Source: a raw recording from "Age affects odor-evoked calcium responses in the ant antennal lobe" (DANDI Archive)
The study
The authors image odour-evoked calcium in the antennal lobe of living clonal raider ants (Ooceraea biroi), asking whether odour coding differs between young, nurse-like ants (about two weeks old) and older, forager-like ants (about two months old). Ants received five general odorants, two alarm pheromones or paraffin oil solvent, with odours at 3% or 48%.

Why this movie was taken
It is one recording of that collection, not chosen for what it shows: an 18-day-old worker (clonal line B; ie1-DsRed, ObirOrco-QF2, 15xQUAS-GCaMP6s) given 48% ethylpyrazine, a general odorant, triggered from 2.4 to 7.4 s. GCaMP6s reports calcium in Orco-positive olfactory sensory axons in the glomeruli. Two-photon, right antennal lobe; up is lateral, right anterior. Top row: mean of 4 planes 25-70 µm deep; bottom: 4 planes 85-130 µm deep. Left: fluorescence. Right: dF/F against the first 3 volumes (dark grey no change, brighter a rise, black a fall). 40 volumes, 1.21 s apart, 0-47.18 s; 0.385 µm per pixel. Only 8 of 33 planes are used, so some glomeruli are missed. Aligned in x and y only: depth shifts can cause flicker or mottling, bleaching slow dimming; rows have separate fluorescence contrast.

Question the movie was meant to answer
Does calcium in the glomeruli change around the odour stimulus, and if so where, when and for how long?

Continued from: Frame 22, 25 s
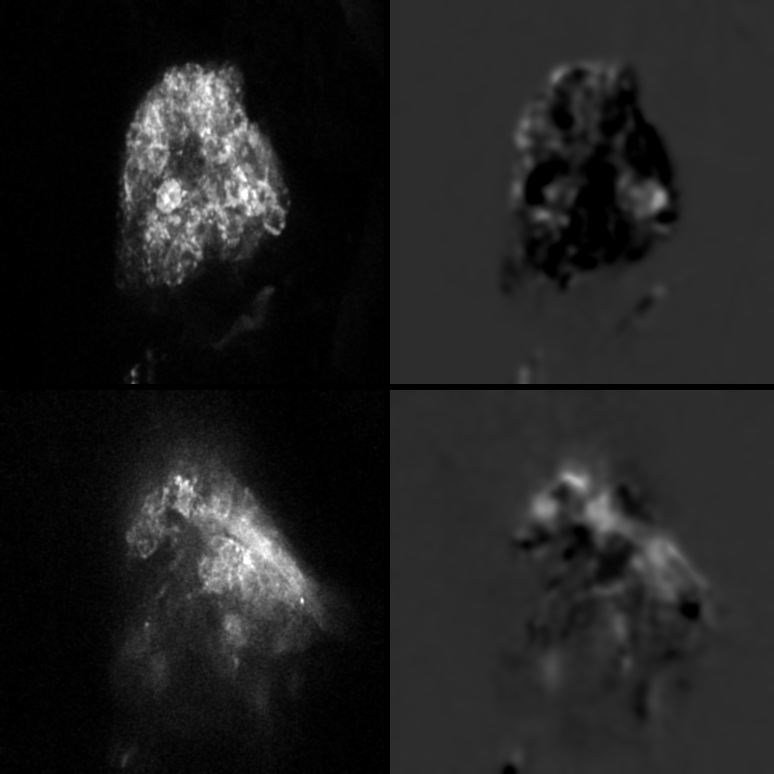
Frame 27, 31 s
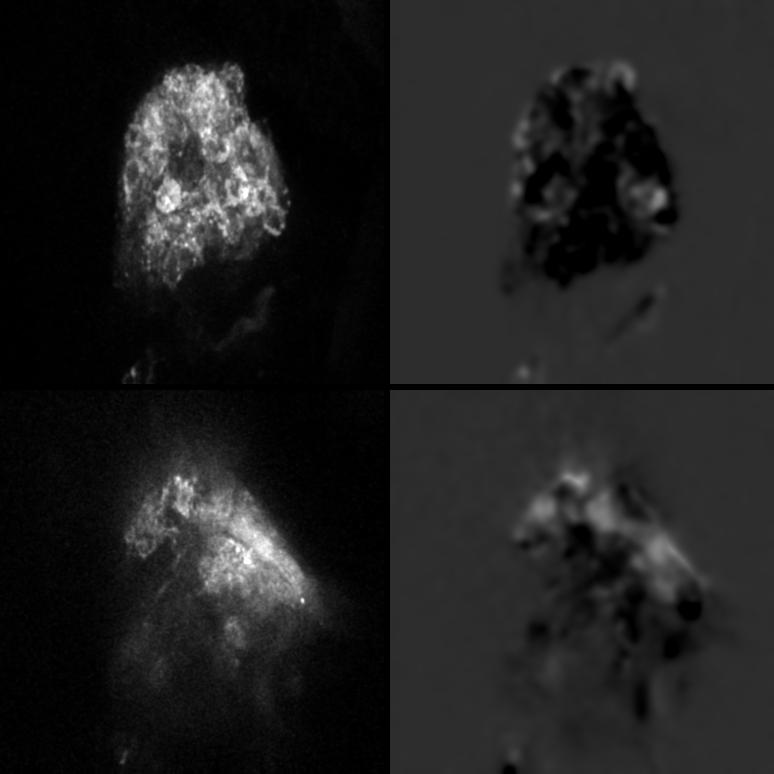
The odour-recruited terminals dim slowly together while the lobe drifts instead of jolting, so its muscles are probably quieter. The deep patch between the lateral and central glomeruli falls from about 55% to 43% above baseline, and the shallow anterior spot from about 85% to 67%, some 24 s after odour offset. The lateral glomerulus's outer cap holds until 30 s and then dims too. Calcium being cleared from these terminals would give such a gradual loss; sustained weak firing or lingering odour could slow it.

Tilt explains other changes better. The elongated medial glomerulus brightens slightly at 27-28 s, fades by 30 s and is below baseline at 31 s, while the strand outside the lobe gains and loses brightness over the same period and dark patches spread through the medial and anterior tissue. In the shallow lobe, a glomerulus at the anterolateral corner gains a ring, as tissue shifting into the planes would. The interior stays broadly below baseline, where steady bleaching probably adds to displacement.

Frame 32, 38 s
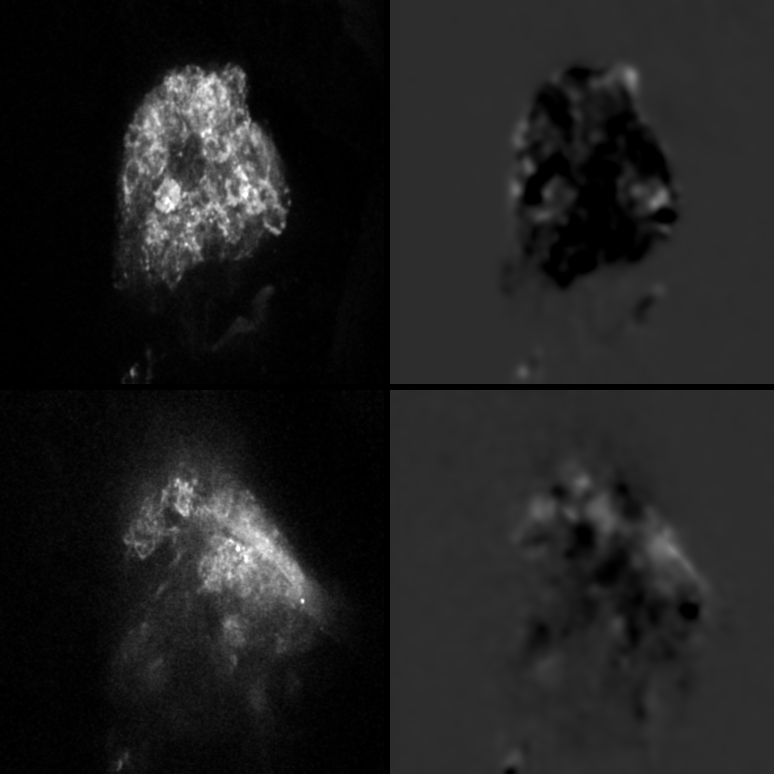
The sensory terminals recruited earlier continue to lose signal about 30 s after odour offset, and no new glomerulus responds while the lobe stays free of jolts. In the deep lobe, the patch between the lateral and central glomeruli and the lateral glomerulus's outer cap weaken by 34 s, partly recover by 36 s, then weaken again, leaving the patch near 24% above baseline, about a quarter of its peak. The shallow anterior spot follows the same course, to about 46%. Slow calcium clearance fits the overall fall.

The ripple on top of it is probably movement. At 38 s many of the medial and anterior dark patches shrink and the strand outside the lobe changes shape; calcium decay would not restore dark tissue, so the lobe probably eases partway towards its starting depth. Bleaching does not reverse either, so it cannot explain those deep losses, but it could contribute to the shallow interior remaining below baseline. The anterolateral glomerulus changes from a ring to a more compact bright area at 38 s, but without an odour pulse to time it, a changing optical cut is likelier than delayed activation.

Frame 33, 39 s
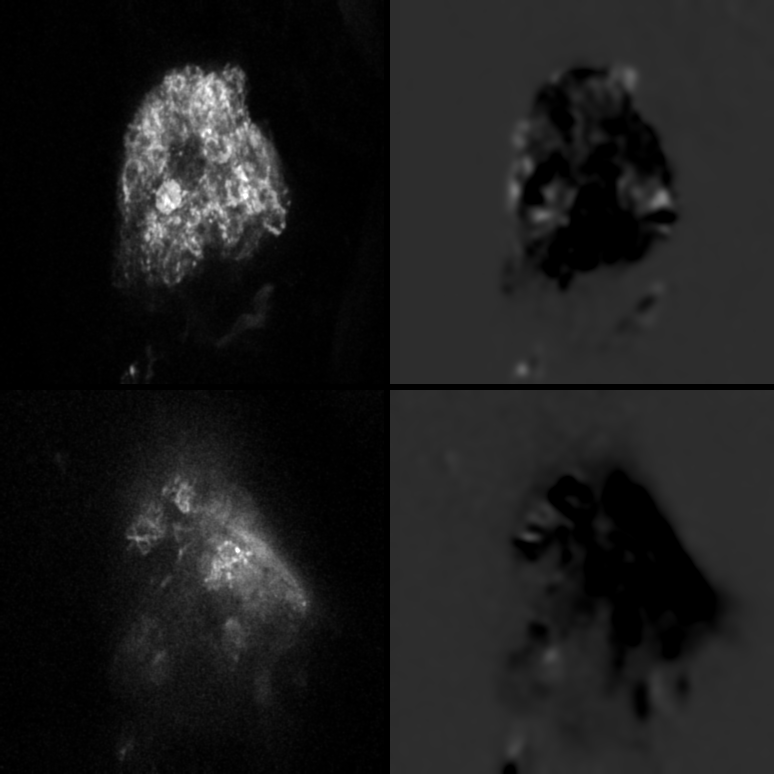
The deep lobe jolts for a fourth time after a quiet stretch of about 15 s, probably from another brief muscle contraction. The probable axon band, the tissue around the central glomerulus and the patch between the lateral and central glomeruli fall below baseline within one volume, about 32 s after odour offset. The central glomerulus keeps its bright, speckled core while the diffuse axon signal around it thins, and the lateral glomerulus breaks into alternating stripes of gain and loss, as displaced tissue would.

Presynaptic inhibition could lower terminal calcium, but it should not rearrange a glomerulus. The patch was already down to about a quarter of its peak, so its loss together with the band reflects the jolt and says little about the odour response.

The shallow lobe largely keeps its outline, with blurrier glomerular rings and only small changes near the anterior spot. The jolt may have struck mainly while the deep planes were scanned, or moved the deep tissue more. A recoil in the next volume would support displacement.

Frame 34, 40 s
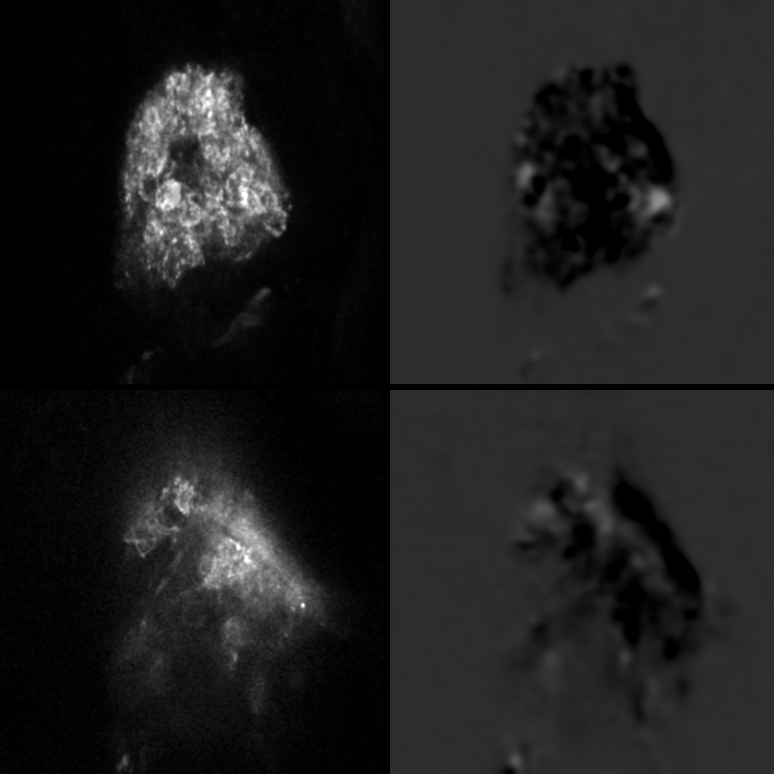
The fourth disturbance now reaches the shallow lobe while the deep lobe recoils, so both probably belong to one brief muscle tug on elastic tissue that outlasted a single volume. In the shallow lobe the glomeruli are cut differently: the anterolateral glomerulus loses its rise as a dark strip forms along the anterior margin, and the anterior spot becomes compact and slightly brighter. About 33 s after odour offset, that small gain follows the jolt, not the odour.

In the deep lobe, diffuse axon signal returns around the central glomerulus, and the large loss shrinks to a strip along the outer anterior edge. The lateral glomerulus loses its stripes, and tissue between it and the central glomerulus rises slightly above baseline. Release from presynaptic inhibition could restore calcium in the axons, but would not also restore glomerular shape. The recovery is incomplete: fine fibres now show medial to the lateral glomerulus, and the elongated medial glomerulus remains mostly below baseline.

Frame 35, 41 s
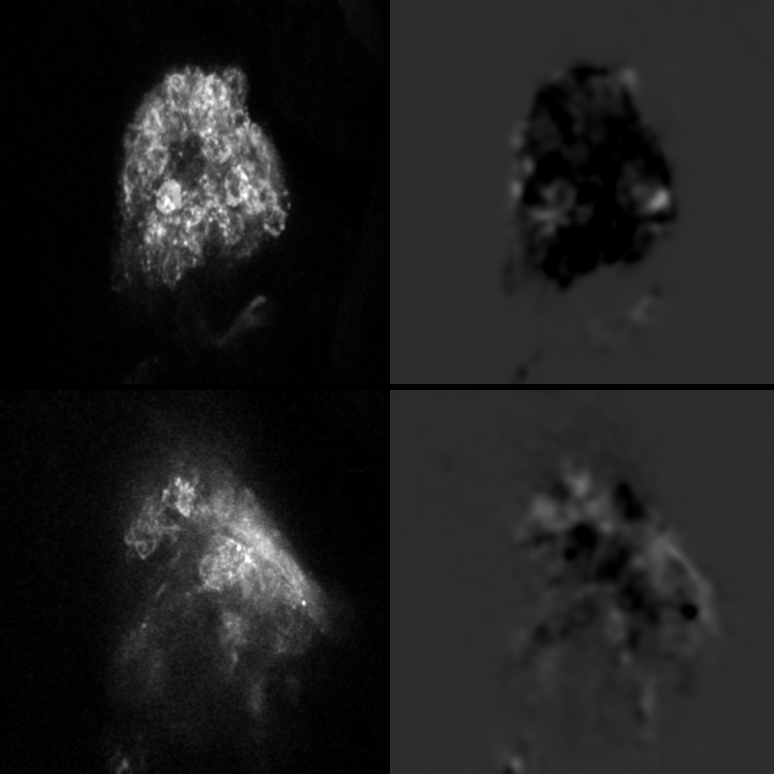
The lobe completes its recoil from the fourth jolt at both depths. In the deep lobe, the continuous loss along the outer anterior edge breaks up within one volume. It leaves two dark remnants, and the probable axon band now carries a thin bright strip. A similar strip appeared at 1 s, before any odour, so returning tissue explains it better than renewed spiking about 34 s after odour offset. The central glomerulus regains a clearer rim, the elongated medial one edges back towards baseline, and the lateral glomerulus's outer cap strengthens.

The shallow lobe regains much the same cut it had at 39 s: the anterolateral rise returns, the glomerulus beside the anterior spot opens into a ring again and the strand outside the lobe bends. Its interior is broadly dark again, but no dimmer overall than before the jolt, so this restores the earlier state and needs no inhibition. The deep patch between the lateral and central glomeruli stays close to baseline, about 10% above it, as a nearly spent calcium response would. The shallow spot remains higher, and a lasting change in the optical cut may contribute there.

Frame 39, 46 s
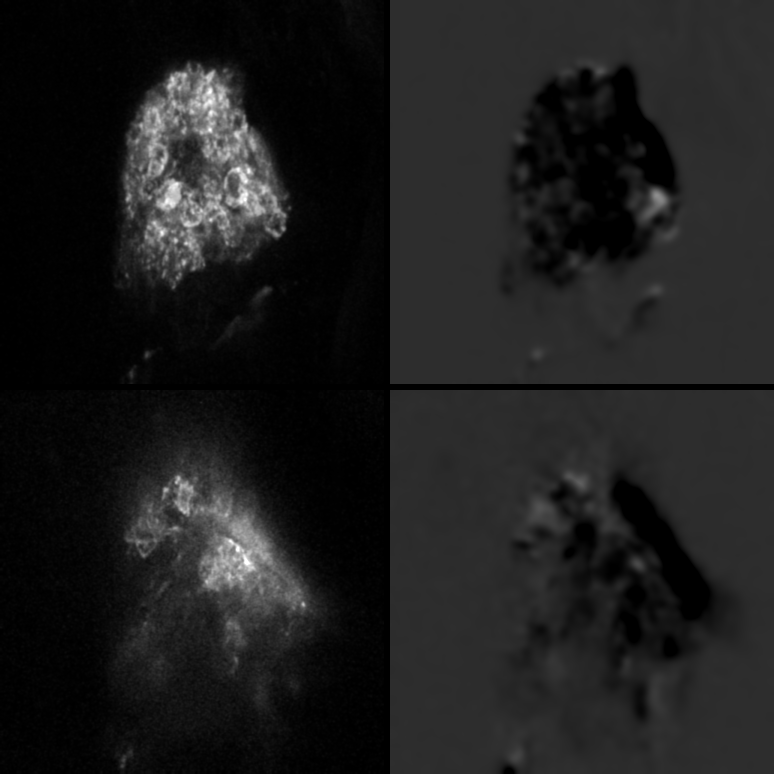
The lobe shifts abruptly again about 39 s after odour offset, probably tugged by a fifth brief muscle contraction. Through 45 s it is mostly quiet, apart from a drift that darkens the medial and anterior deep tissue at 42 s and then partly reverses. At 46 s the outer anterior edge is lost as one continuous strip at both depths, while the lateral glomerulus largely keeps its shape and the central one shows a crisp rim. The strip resembles the partial recoil at 40 s, which suggests a smaller or more tilted displacement than at 39 s. Presynaptic inhibition could dim these axons, but would not move the strand outside the lobe.

Before the shift, the deep patch between the lateral and central glomeruli had fallen to within about 7% of baseline, so its response has essentially ended. The shallow anterior spot had fallen to about 36-40%, less than half its peak; its jump to about 66% in this volume comes with the changed cut and is not activity. Shallow glomeruli now show clearer rings, and the one at the anterolateral corner disappears as the cut changes.

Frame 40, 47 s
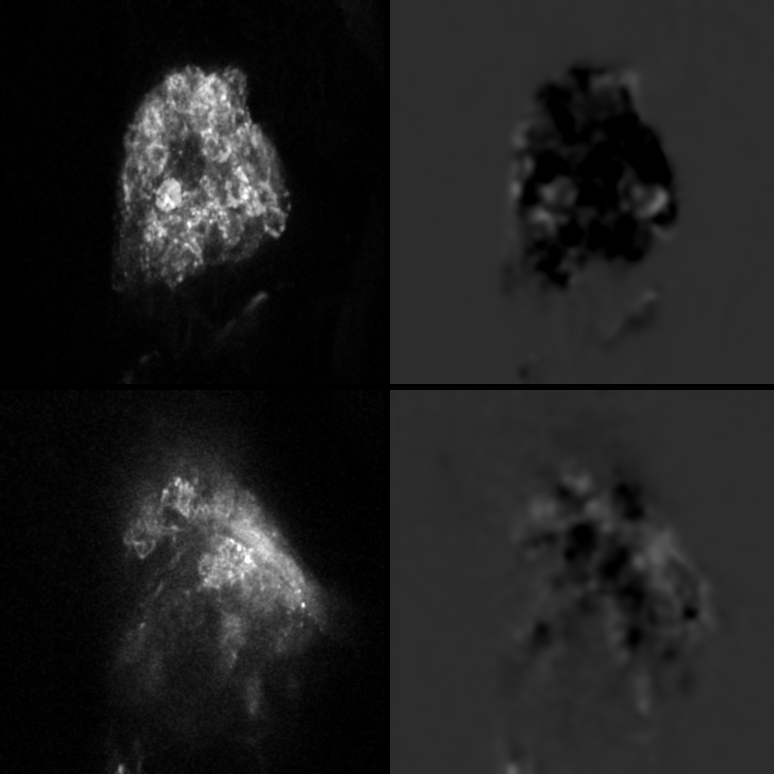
The lobe recoils from its fifth jolt within one volume, again as elastic tissue would after a brief muscle contraction. In the deep lobe, the continuous loss along the outer anterior edge gives way to a few dark remnants, and the probable axon band regains fluorescence beside the central glomerulus. Renewed spiking could brighten these axons, but nearly 40 s after odour offset, tissue returning to the planes is likelier. The shallow lobe returns close to its state at 45 s: its anterolateral corner reappears, while the interior and much of the anterior edge stay below baseline as they were, probably through bleaching as well as displacement. A bright posterior glomerulus regains a ring-like rise and the anterior spot becomes a crescent, both as a changed optical cut would produce.

Across the recording, the best evidence for ethylpyrazine-evoked calcium is the deep patch between the lateral and central glomeruli: it rose from about 7 s, peaked near 90% at 11-13 s and is now within 10% of baseline. The shallow anterior spot rose during the pulse and has fallen to about a third of its plateau. Movement blurs both time courses, and responses in the omitted planes remain possible.

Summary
Orco-positive sensory axons carry odour-driven spikes from the antenna into antennal lobe glomeruli, where GCaMP6s reports their presynaptic calcium. Here ethylpyrazine recruited a small set of sites, late and for a long time, in a lobe that kept moving.

Before and just after the 2.4 s trigger, changes mostly followed tissue borders. A shallow anterior spot then brightened from about 5 s, and a compact deep patch between the lateral and central glomeruli rose steeply from about 7 s. Parts of the probable axon band and of the lateral glomerulus rose too. The patch peaked near 90% above baseline at 11-13 s, stood near 55% at 25 s and was within 10% by 41 s. The spot stayed near 90% until about 21 s and fell to roughly 35-40% by 44-47 s. The central glomerulus did not respond.

Abrupt displacements at about 15, 18, 24, 39-40 and 46 s, probably muscle contractions, briefly erased or redrew anterior tissue; each largely recoiled within one or two volumes. The shallow lobe also dimmed steadily by about 19%, probably mainly bleaching with some displacement.

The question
Yes, probably. Calcium rises in a few places, begins within about 3-6 s of the trigger, outlasts the pulse and takes 20-30 s to decay. The deep patch is the firmest case. In this ant's second ethylpyrazine recording the same patch rises at 7-9 s, peaks near 13 s and decays over about 20 s, with the lobe almost still at onset. The shallow spot is probably real but less clean: it repeats only weakly in that recording and brightens further in some jolts, although two other young ants also show a shallow anterior rise. The axon band and elongated medial glomerulus mix calcium with displacement. This ant's solvent recording shows no comparable compact deep rise, but it is cut differently and moves a lot early, so it is a limited control. Weak, masked or omitted-plane responses remain possible.

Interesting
1. The response starts late and lasts long. The clearest rises begin about 4-6 s after the trigger in the other ethylpyrazine recordings examined, and similarly in an older ant given 3% isopropanol, so odour probably takes seconds to reach the antenna. In another ant, projection neurons returned to baseline several seconds after a 1 s odour (PMC2841603); the longer tail here may reflect lingering odour, continued firing or slow calcium clearance. Moderately confident. Test by measuring odour at the antenna while recording antennal spikes.

2. The brain repeatedly jolts and recoils, at uneven intervals. Antennal, mouthpart or gut muscles could pull it. The second ethylpyrazine recording has one clear jolt and the solvent recording also moves, so odour need not be the cause. Displacement is very likely, its source uncertain. Test by filming these muscles during odour and solvent trials, or by blocking muscle contraction.

3. A bright posterior shallow glomerulus mostly holds its signal while its surroundings dim by about 15%, and it also dims less than its surroundings in the second recording. Its axons might be more numerous, express more reporter or fire spontaneously; a changed optical cut could also do this. Low confidence. Test with motion-corrected recordings without odour, a structural marker and silencing of antennal input.

